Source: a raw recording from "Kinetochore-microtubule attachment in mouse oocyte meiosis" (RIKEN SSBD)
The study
The authors examine how the stability of attachments between kinetochores and microtubules is regulated during meiosis I in mouse oocytes, looking at Aurora B/C kinase, PP2A-B56 phosphatase and stretching of the bivalents (paired homologous chromosomes).

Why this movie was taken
It is one of a set of recordings of oocytes expressing mNeonGreen-Nsl1, PP2A-B56ε-mNeonGreen or a PP2A-B56ε-mNeonGreen-Nsl1 fusion; Nsl1 is a kinetochore protein. Which one this oocyte had is not recorded; the file name lists only the two Nsl1 constructs. Left panel: confocal fluorescence, a maximum projection of 17 planes 1.5 µm apart, so depth is lost; green is the fusion, magenta is H2B-mCherry (chromosomes). Right panel: transmitted light, middle plane only. The field is 30 µm, 0.068 µm per pixel. There are 90 frames about 10 min apart, from 0 to 891.7 min; the meiotic stage at the first frame is not recorded. Jumps of the whole field are probably the microscope re-centring. Images are smoothed, with one fixed contrast per channel for this movie; a weak channel may show mostly background, and bleaching is uncorrected.

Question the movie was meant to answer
Where is the green fusion over time, and how do the chromosomes behave in an oocyte expressing it?

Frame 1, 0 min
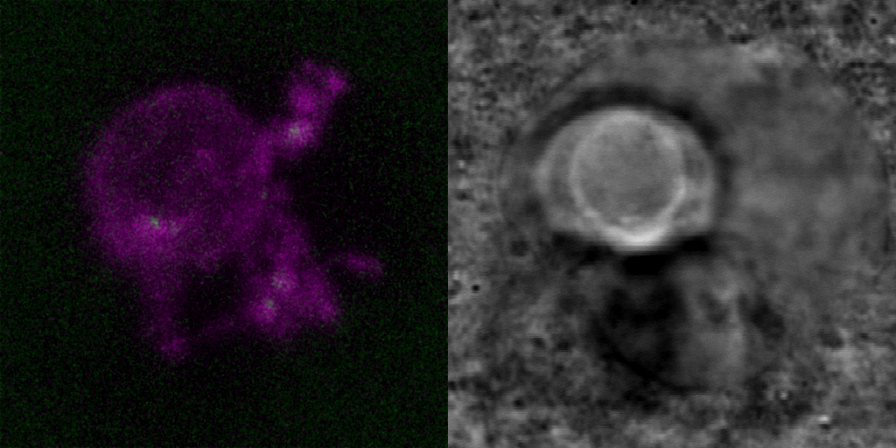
This is a fully grown mouse oocyte still arrested in prophase I, with its germinal vesicle (nucleus) intact. In transmitted light, a smooth nucleoplasm roughly 25 µm across is set apart from granular cytoplasm and holds a large, refractile nucleolus. H2B-mCherry shows that the chromatin coats this nucleolus as a shell and extends in strands and clumps across the nucleoplasm. Individual bivalents cannot yet be recognised, which fits chromosomes that have not condensed for division. A second round, dark, out-of-focus body lies against the nucleus; it lacks the nucleolus's refractile look and could be a vacuole or an oil droplet left by microinjection.

When meiosis resumes, the envelope breaks down, bivalents condense and a spindle assembles without centrioles. Kinetochores must then attach homologous centromeres to opposite poles. Aurora B/C destabilises attachments by phosphorylating kinetochore proteins, while PP2A-B56 opposes it; stretching of bivalents is thought to help shift that balance. Nsl1 belongs to the Mis12 complex of the outer kinetochore, so fusing B56ε to it would hold phosphatase there and might stabilise attachments early. Whether this oocyte carries that fusion or the Nsl1 control is unknown.

The mNeonGreen fusion is weak and dimmer in the nucleoplasm than in the cytoplasm, so a closed envelope probably keeps most of it out. A few faint foci on the densest chromatin are probably clustered centromeres. With the nucleus closed, there is no spindle attachment to test yet.

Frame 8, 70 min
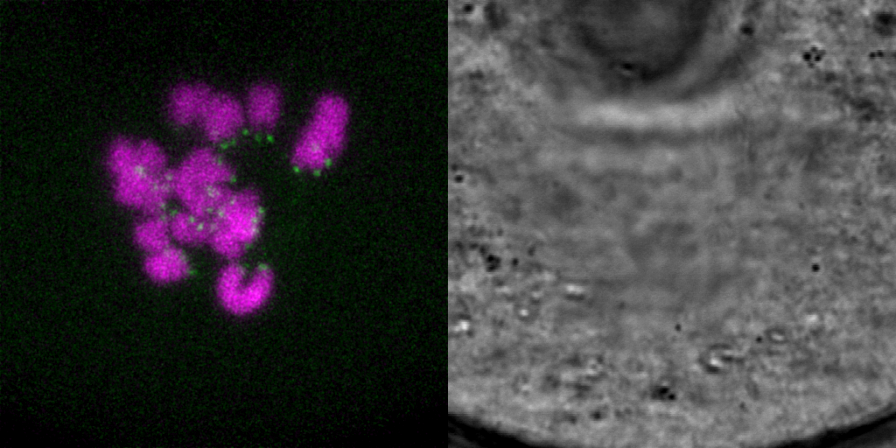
The oocyte has resumed meiosis and reached early prometaphase I. By 20 min the large nucleolus is no longer visible and H2B-mCherry chromatin is collapsing inward. At that frame the nuclear outline still shows, yet the fusion has entered the nucleus: its haze there is about twice that of the cytoplasm, and it stains the chromatin broadly. By 30 min both the outline and the haze are gone, so the envelope breaks down between about 20 and 30 min. The brief nuclear excess suggests import or binding just before breakdown rather than leakage alone. Condensation packs the chromatin into a tight, brighter mass, which from 50 to 70 min loosens into separate thick bivalents.

The fusion now marks discrete puncta at bivalent ends, as expected for kinetochores on mouse telocentric chromosomes, confirming the tentative early foci. Many peripheral bivalents point these ends inward, and a U-shaped one holds both tips on the same side. Probably a young microtubule ball lies among them, pulling on kinetochores or pushing arms outward; microtubules are unlabelled. There is no clear bipolar stretching yet, and the localisation fits either Nsl1 construct.

The dark round body outlasts the nucleus and stays in the cytoplasm, which fits a vacuole or, more likely, an oil droplet left by injection.

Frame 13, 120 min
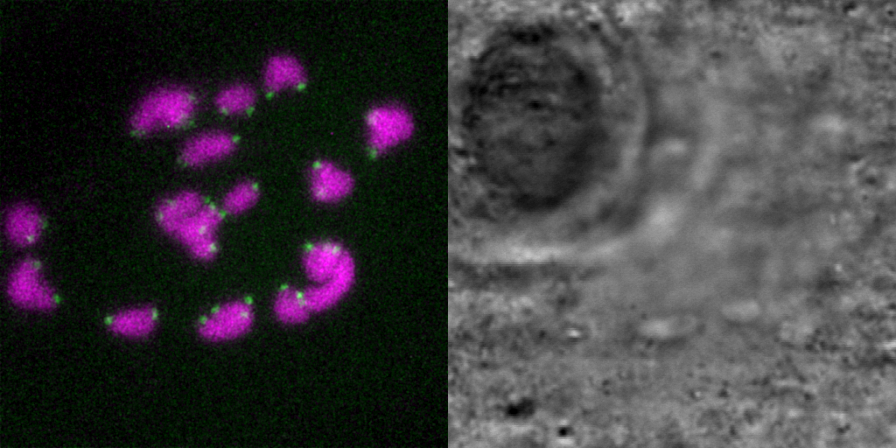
The bivalents are spreading outward through prometaphase I, from a clump about 16 µm across to an open, irregular ring of roughly 27 µm. Most of this happens by about 110 min and then slows. Individual bivalents separate early, by 80 to 90 min, while a few stay grouped inside the ring, perhaps because they lie above or below its centre in the projection.

In other mouse oocytes, a growing microtubule ball carries bivalents outward and arranges them as a belt around the early spindle. That probably applies here and strengthens the earlier inference, though microtubules are unlabelled. The vacuole or droplet lies beside a gap in the ring and may obstruct the spread.

The fusion stays in kinetochore puncta. Many peripheral bivalents keep theirs on the inward face, while some show puncta at both ends along the ring, suggesting that homologous kinetochores are separating sideways. The bivalents remain compact, without common alignment or clear stretching, so stable biorientation is not yet evident.

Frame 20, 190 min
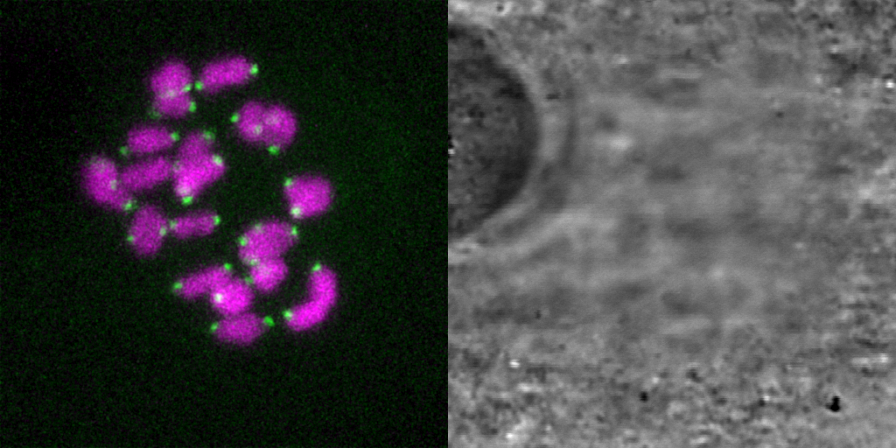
The bivalents are moving from the prometaphase belt toward biorientation as a bipolar spindle axis probably emerges. The open ring contracts mainly along one direction, from about 28 to 18 µm, while its other dimension stays near 20 µm. By 170 min several central bivalents lie side by side with fusion-marked kinetochores at opposite ends, and two outliers near the vacuole or droplet rejoin the group by 190 min. Such shared alignment suggests that microtubules are pulling homologous kinetochores toward opposite poles. Transmitted light shows a relatively granule-poor zone with faint streaks along that axis, consistent with a spindle but not proof of one.

Biorientation is incomplete: a triangular bivalent and a curved one on the side away from the droplet still have both kinetochores facing inward, and there is no single metaphase plate. Some puncta now sit just beyond the chromatin ends, hinting at tension, although stretching is modest.

The fusion stays at kinetochores without visibly spreading along the arms, and its puncta brighten by about half between 120 and 190 min while the surrounding haze hardly changes. More fusion is therefore loading onto kinetochores as attachments mature, although continuing translation of the injected message could supply it. In mouse oocytes PP2A-B56 is reported to accumulate at kinetochores toward metaphase I (PMC7072534), but the Nsl1 control could also load more, so construct identity remains unresolved.

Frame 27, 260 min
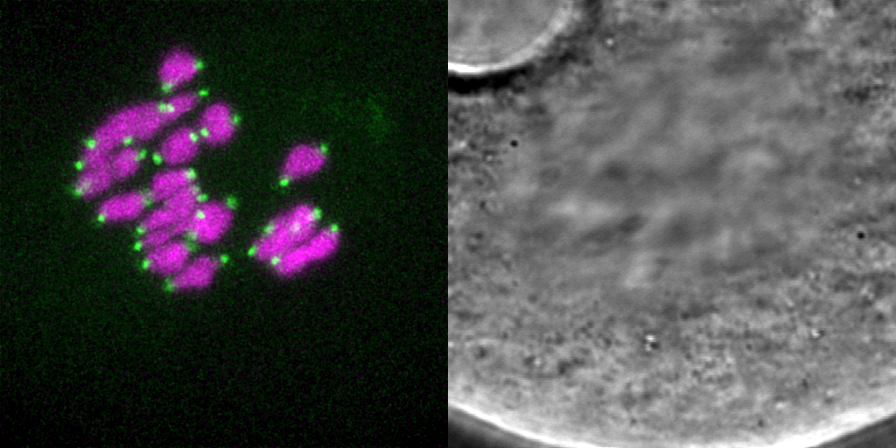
The bivalents have become largely bioriented in late prometaphase I, but they have not congressed into one plate. Alignment comes first: by 220 min most share a slanted axis with kinetochore puncta at opposite ends, and the curved bivalent that faced inward has straightened along it. Opposing microtubule pulls on homologous kinetochores best explain this, and many puncta now sit beyond the chromatin tips, as tension would produce.

Positioning along the axis lags. One bivalent is left well apart by 240 min, and a small cluster separates between 250 and 260 min, while the rest pack into a curved band. These outliers are axially oriented, so unequal pulling or incomplete congression is likelier than absent attachment. Nearly four hours after envelope breakdown, this need not be abnormal.

The fusion stays at kinetochores, and its puncta continue to brighten modestly; a faint haze ahead of the outliers persists from 210 min, possibly a spindle pole. The cell surface enters view, but recentring prevents inferring spindle migration.

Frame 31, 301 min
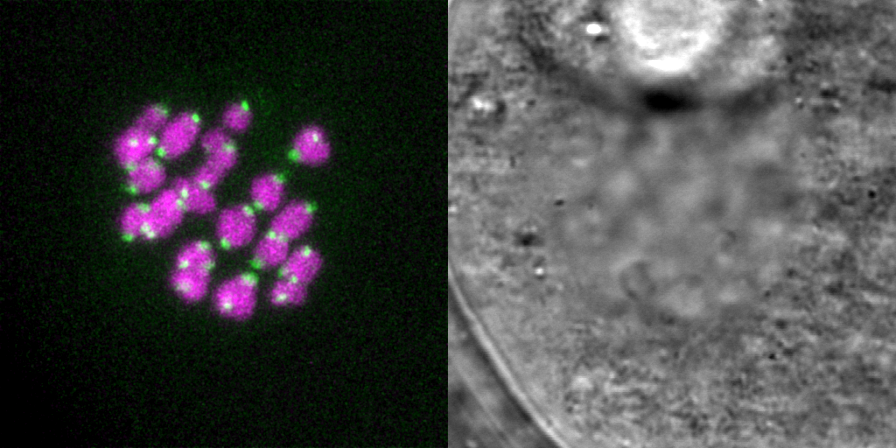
The bivalents are now spread across an open array instead of a curved band with outliers, but much of this is probably a change of view as the spindle tilts. The band and its detached bivalents are still distinct at 271 min; by 281 min the gap closes, and by 301 min bivalents are scattered over about 14 to 15 µm. They look shorter and rounder, more kinetochore puncta overlie chromatin, and the granule-poor zone has become more rounded, all expected as the axis turns toward the viewer. The haze suspected to mark a pole also shifts inward and fades. The droplet and cell surface swing the same way around the chromosomes, so the whole oocyte may have rolled.

True loss of alignment or tension could contribute, so the shortening should not be read as relaxation. Many bivalents still carry fusion-marked kinetochores at opposite ends along a common slant, arguing against wholesale loss of biorientation. Anaphase is not evident. The earlier outliers may likewise have partly reflected viewing angle.

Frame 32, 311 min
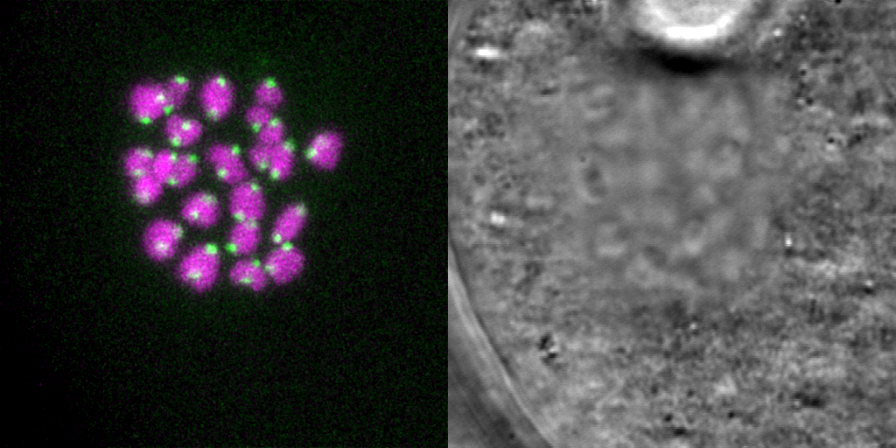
The bivalents are probably held in a loose metaphase-like plate that is now seen closer to face-on, rather than scattering. The array stays about 14 to 15 µm across, but its members separate in projection into roughly 20 bodies, the number of bivalents expected in a mouse oocyte, although touching ones make the count uncertain. Most look short and oval, with paired fusion-marked kinetochores close together or overlying chromatin, as foreshortening would produce. Transmitted light, which samples only the middle plane, shows clearer rounded outlines across the granule-poor zone. If these are chromosomes, many lie at a similar depth, which supports the tilt explanation.

The shared slant is looser, and some bivalents now point more upright, so further rotation or real local reorientation is possible. One bivalent remains apart at the edge near the droplet. No homologue separation is evident, the fusion stays at kinetochores, and stretching cannot be judged reliably from this angle.

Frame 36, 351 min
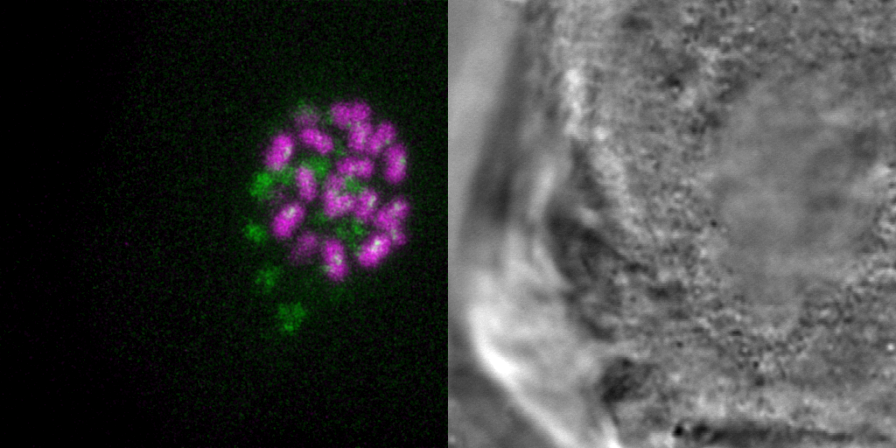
The bivalents first settle into one plate seen nearly end-on, and then the homologues very probably separate. The outlier joins the rim by 331 min, and paired kinetochores still overlie each rounded body, as expected for bivalents viewed along the spindle axis.

The state changes between 331 and 341 min. The chromosomes become thin rods or V-shapes, many with one central fusion signal, and their outlines vanish from the middle transmitted-light plane. By 351 min the array has tightened from about 14 µm to 10 by 12 µm, about 17 to 20 bodies remain, and the projected H2B-mCherry signal is about half that at 331 min. Anaphase I along the line of sight best explains this: sister arms splay from each kinetochore while the other set leaves the imaged depth, although that set is not seen. It comes just over five hours after envelope breakdown; in three other oocytes of this dataset, separated sets appear about five to seven hours after it.

The fusion drops at kinetochores to about two thirds of its metaphase level at 341 min and half at 351. New, ragged fusion-channel clumps, each 1 to 3 µm across, lie among and beyond the chromosomes, some without chromatin. In another oocyte similar clumps lie to one side of an anaphase set, where the spindle midzone should be, so midzone material seen in cross-section is the likeliest identity; aggregates or autofluorescence remain possible.

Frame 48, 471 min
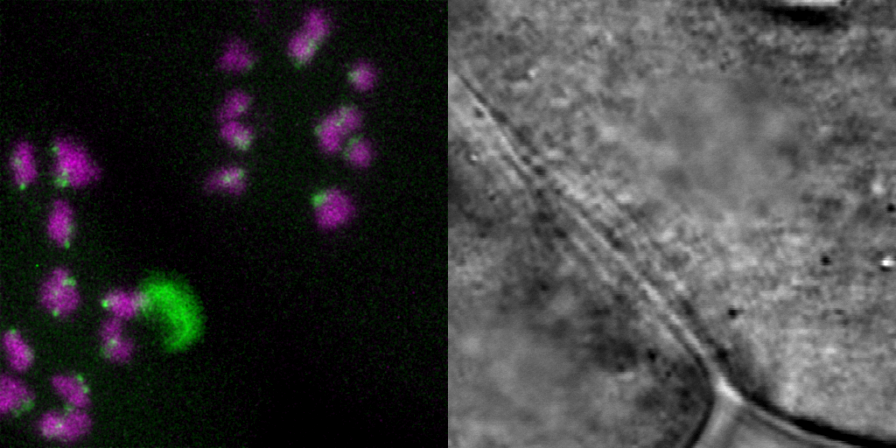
The oocyte has probably completed meiosis I and entered meiosis II without rebuilding a nucleus. By 361 to 371 min the followed chromosomes pack into a compact ring, and from 381 to 401 min they form a bar about 10 by 5 µm, as expected for a telophase set. The fusion almost disappears from this set, to less than a fifth of its metaphase kinetochore level, while H2B-mCherry stays bright, so depth alone does not explain the loss. The set loosens from 411 min, the fusion returns as kinetochore puncta, and by 471 min individual chromosomes form an open array around a clear zone, resembling prometaphase II. The droplet lies in this cell, which is therefore probably the oocyte.

A second set enters view from 431 to 441 min, across a membrane contact at least 28 µm long, and also carries puncta. No zona separates the two cells, so the neighbour is probably the first polar body. This strongly supports anaphase I around 341 to 351 min. The contact alone does not show that the polar body is abnormally large.

A bright fusion-channel crescent about 6 µm long, faint at 381 min and strong from 391, lies close to the contact, on the polar-body side. A midbody is the likeliest identity, since mouse oocytes form a ring-shaped meiotic midbody between egg and polar body (PMC10654508), but nothing here labels it independently.

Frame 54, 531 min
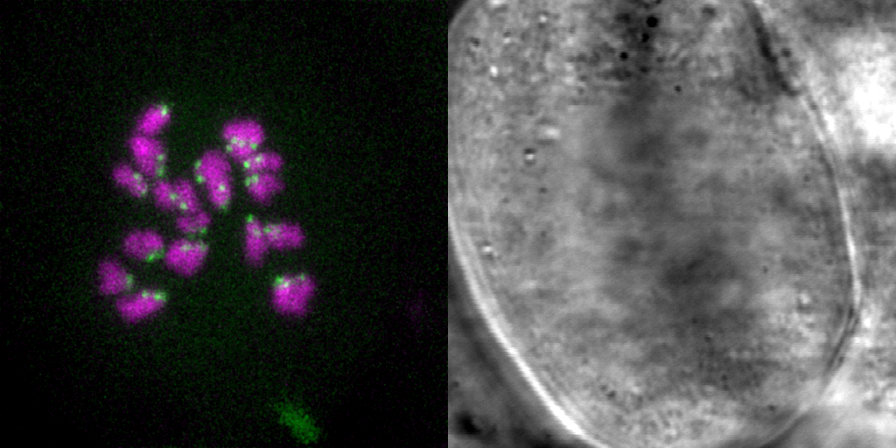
Recentring now carries the view from the oocyte's chromosomes to the neighbour's: the oocyte set slides toward the edge from 481 min and is almost out of view by 531. The cell now followed, which holds the second set, is probably the first polar body. Its chromosomes are gathering in a prometaphase II-like state. An array spread over at least 20 µm and extending out of view at 481 min becomes a loose group about 15 µm across by 531 min. The shape changes from frame to frame, so rotation may contribute, but microtubules are probably drawing the chromosomes together. Most of the roughly 17 to 20 bodies carry fusion-marked kinetochores, often as paired puncta at one end, as expected for telocentric sister pairs. Many pairs point inward and no plate has formed, so sister biorientation is not established.

The crescent touches chromatin in projection early but lies about 8 µm from it by 531 min, staying near the side that faces the oocyte. Its brightness fluctuates, perhaps with depth, and it does not behave like kinetochore-bound fusion; a midbody fits this place.

This cell is only about 24 to 27 µm wide, though longer than the field. Two equal halves of a mouse oocyte, usually 70 to 80 µm across, would be far larger, so a nearly equal division is unlikely. Its chromatin stays condensed, suggesting M-phase activity persists.

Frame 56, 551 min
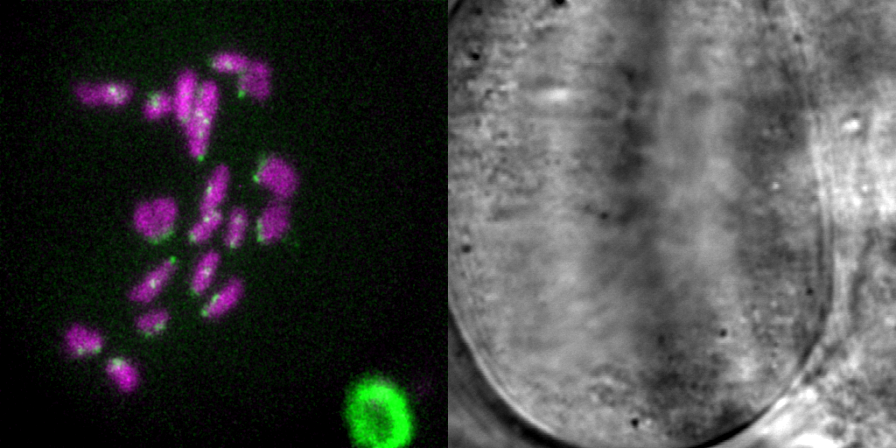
The chromosomes remain in a prometaphase II-like state, and the gathering seen at 531 min does not last. The group broadens sideways by 541 min, then turns into a loose band about 22 µm long by 551 min. Microtubules may be reorganising or rotating the array, but rolling of the cell could contribute, so this is not clear loss of attachment.

Many chromosomes now look slim and share a slant, probably because sister chromatids are seen edge-on, while rounder ones show the pair face-on with both fusion-marked kinetochores along one edge. Some slim chromosomes carry two puncta 1.5 to 2 µm apart along the slant. Sister kinetochores may be pulled apart there, but orientation is mixed, no plate forms and no separated sets appear.

The crescent now appears as a bright ring about 6 by 5 µm with a dark centre, overlying the cell margin and apparently outside it by 551 min. The earlier crescent was probably the same ring seen obliquely. This shape and its position near the oocyte fit a midbody remnant, which in mouse oocytes keeps a ring and can persist into metaphase II (PMC10654508); a coated vesicle or debris is less likely but not excluded. Its brightening probably reflects better focus or a face-on view.

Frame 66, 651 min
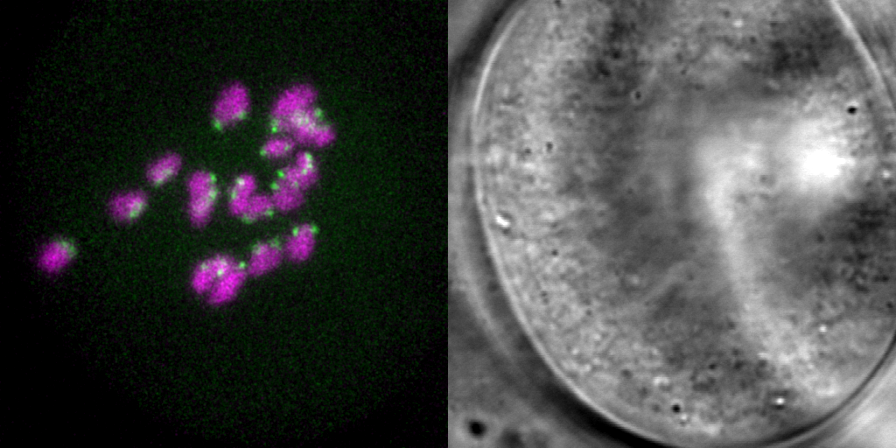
The chromosomes remain condensed in a prometaphase II-like state, reorganising repeatedly without progressing to a plate. The array spreads to about 25 µm by 571 min, draws together by 581, then reopens as an arc and loose groups, with one chromosome well apart at 651. Rolling may contribute, but changing neighbours and orientations suggest that the chromosomes also move independently, probably on unstable or uncoordinated microtubules.

Most retain paired fusion puncta along one end or edge, often close together, and several at 621 min point these ends toward one another. This weakens the suggestion at 551 min that sister kinetochores were being pulled apart: no sustained, shared tension axis follows. Sister chromatids have not visibly separated.

The stable metaphase II plate expected a few hours after anaphase I is a property of the oocyte, whereas this is probably the polar body, so its absence about five hours later is not a delay in the oocyte. Two other oocytes of this dataset likewise extrude a polar body whose chromosomes stay condensed and scattered for hours. A poorly organised spindle could explain the disorder, and microtubules are unlabelled. Persistent kinetochore fusion still does not identify the construct.

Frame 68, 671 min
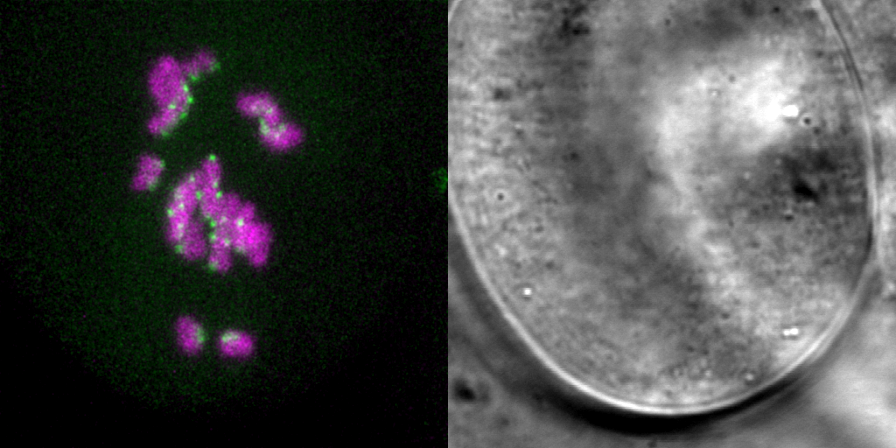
The chromosomes remain condensed in a prometaphase II-like state, and their regrouping still produces no plate. By 661 min the array becomes a crooked chain about 22 µm long. The three chromosomes strung out on one side at 651 swing around with it, keeping their row, so part of this change is probably rotation of the array or rolling of the cell. By 671 the row has broken up: two chromosomes remain well apart, and the third has probably joined a new central cluster 7 to 8 µm across. That local gathering is harder to explain by viewing angle alone and suggests uneven microtubule pulling or self-gathering, though microtubules are unlabelled.

The fusion stays in kinetochore puncta, which form short rows within the cluster. The two stragglers carry theirs on facing edges, so sister biorientation is still not evident, and no sister separation is visible.

A faint fusion-channel body reappears just outside the cell margin, possibly the earlier hollow body.

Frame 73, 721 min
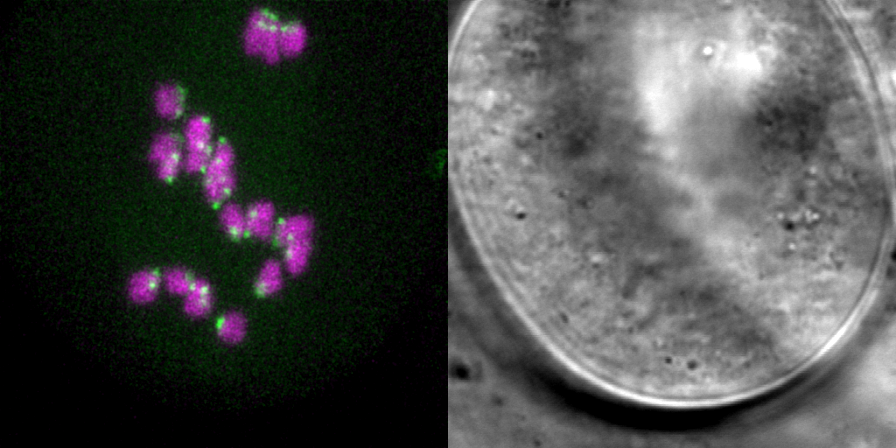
The chromosomes are still condensed in a prometaphase II-like state about six hours after the presumed anaphase I, and they keep being rearranged without reaching a plate. The 671 min cluster is transient: by 681 min it opens into rods sharing one axis, by 701 min several lie nearly perpendicular to that axis, and by 711 min orientations are mixed. Meanwhile, what is probably the straggler pair swings around one side of the array. By 721 min most chromosomes form a winding chain, with a small group about 8 µm beyond one end.

The cell margin and the faint body outside the cell stay nearly in place, but a rounded cell can roll within a fixed outline, so rolling remains possible. The changing neighbours argue that chromosomes also move within the cell. An unstable spindle turning and reshaping, or cytoplasmic flow carrying poorly anchored chromosomes, could do this; microtubules are unlabelled.

The fusion remains in paired kinetochore puncta, mostly along one end or edge. Neither alignment persists, so stable sister biorientation is unlikely, and sisters have not visibly separated.

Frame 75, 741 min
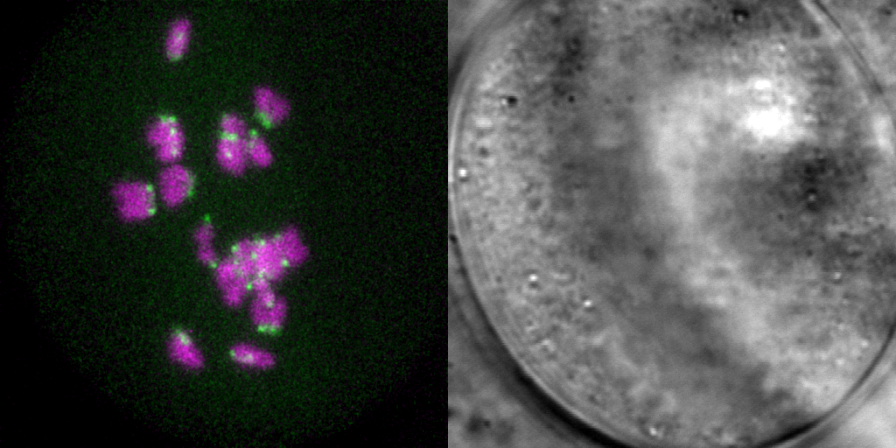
The chromosomes are still condensed and unaligned in a prometaphase II-like state, and their regrouping remains fast and reversible. The winding chain breaks by 731 min into two clusters with scattered single chromosomes, and the array's long dimension turns from along the cell to across it. By 741 min it runs lengthwise again over about 23 µm, with a single cluster 6 to 7 µm across and the rest dispersed. Clusters forming and dissolving are hard to explain by rolling of the cell alone, although a rounded cell could also roll within its outline. Probably an unstable spindle or cytoplasmic flow gathers chromosomes without holding them.

Beside the cluster, one thin, dim chromosome now carries fusion puncta just beyond both tips, about 3 µm apart. Opposed microtubule pulling on its sister kinetochores could stretch it this way, but two chromatids lying end to end would look similar, and this is a single frame. Most others keep paired kinetochores along one edge, so general sister separation is not evident.

